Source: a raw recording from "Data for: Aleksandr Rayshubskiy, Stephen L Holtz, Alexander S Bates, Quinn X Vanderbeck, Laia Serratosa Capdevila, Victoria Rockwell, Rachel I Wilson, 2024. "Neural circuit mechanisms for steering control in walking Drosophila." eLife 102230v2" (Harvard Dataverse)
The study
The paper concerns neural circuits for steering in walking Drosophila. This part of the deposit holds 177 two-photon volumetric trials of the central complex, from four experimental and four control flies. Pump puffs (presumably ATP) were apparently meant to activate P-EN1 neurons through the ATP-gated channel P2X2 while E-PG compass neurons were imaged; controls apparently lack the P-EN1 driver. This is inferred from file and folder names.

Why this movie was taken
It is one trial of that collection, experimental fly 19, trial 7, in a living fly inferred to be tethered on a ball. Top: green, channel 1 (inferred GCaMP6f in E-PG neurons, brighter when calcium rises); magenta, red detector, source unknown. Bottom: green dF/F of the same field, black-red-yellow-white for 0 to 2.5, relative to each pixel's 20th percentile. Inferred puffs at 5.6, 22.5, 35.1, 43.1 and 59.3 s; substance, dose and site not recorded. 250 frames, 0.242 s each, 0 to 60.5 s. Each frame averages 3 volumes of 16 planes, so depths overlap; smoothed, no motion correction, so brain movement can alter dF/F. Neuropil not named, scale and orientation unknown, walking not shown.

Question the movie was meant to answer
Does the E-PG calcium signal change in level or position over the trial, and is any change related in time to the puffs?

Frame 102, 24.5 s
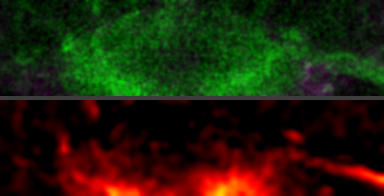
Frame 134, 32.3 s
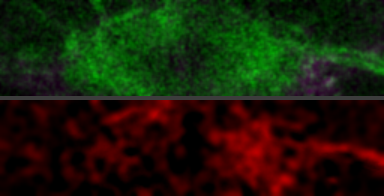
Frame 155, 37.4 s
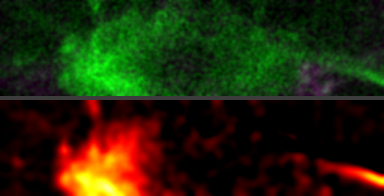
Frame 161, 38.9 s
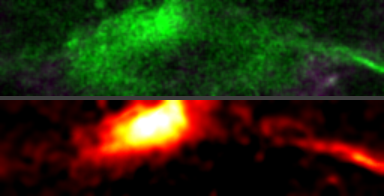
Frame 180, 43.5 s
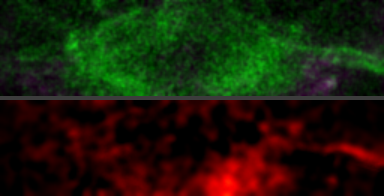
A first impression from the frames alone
The puff-associated bump is replaced by a strong bump on the roughly opposite flank. After the surge low on the process side, the opposite flank became strongly active by about 25.3, 37.4 and 44.7 s. It held the bump before the second and fourth puffs, so the ring may be restoring an earlier heading kept in partner cells or landmark input. Before the third puff both flanks were only faintly active, yet the bump still crossed to that flank. That favours a rebound: adaptation of the driven E-PG or P-EN1 cells, or release of the opposite side from inhibition. A turn triggered by the displacement is a third possibility. The first puff differed, with a return over the arch by about 9 s, and the movie ends too soon after the fifth.

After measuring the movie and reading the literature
Fly compass bump sometimes returns after forced jump
In one recording, a drug puff forced the fly's compass signal to one spot and a strong signal then appeared on the opposite side after 2 of 4 puffs, no more often than after the signal's own wandering; the source paper already reports such returns and links them to corrective turns.

In a walking fly, E-PG neurons carry one bump of activity around a ring that stands for heading. Here each puff, inferred to excite P-EN1 cells, drags the bump to one place, low on the process side (338-348 deg). The first reader saw a strong bump on the opposite flank after puffs 2, 3 and 4, and proposed restoration, rebound or a turn.

The pixels support a sustained opposite bump in 2 of 4 testable puffs: left flank 1.31 and 1.22 dF/F at 25.2 and 37.3 s. After puff 4 the left glows for two frames (0.79), then the driven side fires at 1.99, above its own puff surge. Puff 1 regains its start only at 3.35 s. Nor is the switch special to puffs: 5 of 10 unpuffed right bumps are followed by a left bump. Brain movement is large, but registration and three masks leave the pattern. Depth and time averaging, and the cropped ring bottom, hide the path taken.

Restoration came out at chance: 7 of 14 puffs revisit the pre-puff phase within 5 s, against 7.1 expected from occupancy. Rebound fares no better as a rule: the bump is never more antipodal than at random times, and in fly 17 visits the antipode after 1 of 10 puffs. Against my reading, in this movie it visits the antipode after 4 of 4, so a weak rebound in this fly cannot be excluded; in three of the four that place is also the start. Power is low: two flies, 14 puffs.

The source paper, which had ball data, explains the confound. It reports that P-EN1 stimulation makes the bump jump, that a compensatory turn usually follows after a variable delay, and that the bump returns in 40% of trials. The bump jumped to the same place each time, so puffs were hand-timed for the largest jumps. Here four of five puffs came with the bump stable at 161-177 deg: 'opposite flank' and 'earlier heading' are the same place by design. Control jumps, called coincidental, returned 35% of the time.

What is seen is the surge, the scattered exits and, in some puffs, a return. That turns cause the returns is the paper's result, not tested here, and wandering alone fits these movies nearly as well. Puff 3, which crossed although the last clear bump was on the driven side, is one case. The nearest opened paper is the source itself (PMC12279373), and nothing firm is left as new.

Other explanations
1. Spontaneous wandering after the surge, without goal-directed correction (about 33%). For: 5 of 10 unpuffed right bumps lead to a left bump against 2 of 4 puffed; returns at chance; control bump wanders; paper gives 35% returns after coincidental control jumps. Against: the paper's turn direction opposes jump direction over 53 trials; puffs 2 and 3 are at percentiles 91 and 89.

2. Intrinsic rebound, adaptation or disinhibition (about 10%). For: in this movie the bump visits the antipode (within 22.5 deg, two frames) within 5 s after 4 of 4 puffs, and at 3-5 s three of four lie 144-173 deg from the surge; puff 3 went left although its last clear bump was on the right. Against: those antipodes equal the start in three of four; over both flies visits are 5 of 14, so 1 of 10 in fly 17; mean cos(post-surge) is +0.49, +0.20 and -0.19 in the three windows, never more antipodal than random times (p 0.998, 0.96, 0.39; fly 19 alone 0.82, 0.52, 0.22). The driven flank refires at 45.3 s. A weak or late rebound in fly 19 is not excluded with four puffs.

3. Stored heading or landmark input without a turn (about 5%). Predicts pre-phase return, which is at chance here. Cannot be separated from a turn without ball data.

4. Motion, projection or averaging artefact as the cause of the switch (about 2%). Registration and three masks leave it.

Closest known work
PMC12279373 (source paper, opened) is nearest: same preparation, stimulus, jump and return in 40% of trials. It selected stable, returning trials; left over here are a crossing with no stable start (1 puff) and a snap back to the driven side (1 puff), neither above chance wandering.

Green et al. 2019, Nature Neuroscience: known only through the source's citations; the id I guessed was not in the open collection.

PMC10881397 (opened in passages): corrected and uncorrected visual cue jumps; P2X2 was in PFL2, not P-EN1.

PMC5440168 (seen in search, not opened): P-EN to E-PG velocity integration. PMC9286743 (seen in search, not opened): ring attractor model.

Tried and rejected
Rebound to a fixed antipode: not supported as a rule across both flies, though 4 of 4 antipode visits in this movie go against rejecting it for fly 19. Restoration of the pre-puff phase: no better than chance, low power (14 puffs, two flies, hand-timed phases, oblique partial ring). The same measures do detect the visible surge and the return after puff 2. My first draft leaned on single returns without a chance rate; the occupancy null lowered that. Artefact checks: registration, shift correlation, three masks. Same-fly no-puff control failed (fly19_trial11 is stripes). Ball rotation, darkness and landmark tests not possible.

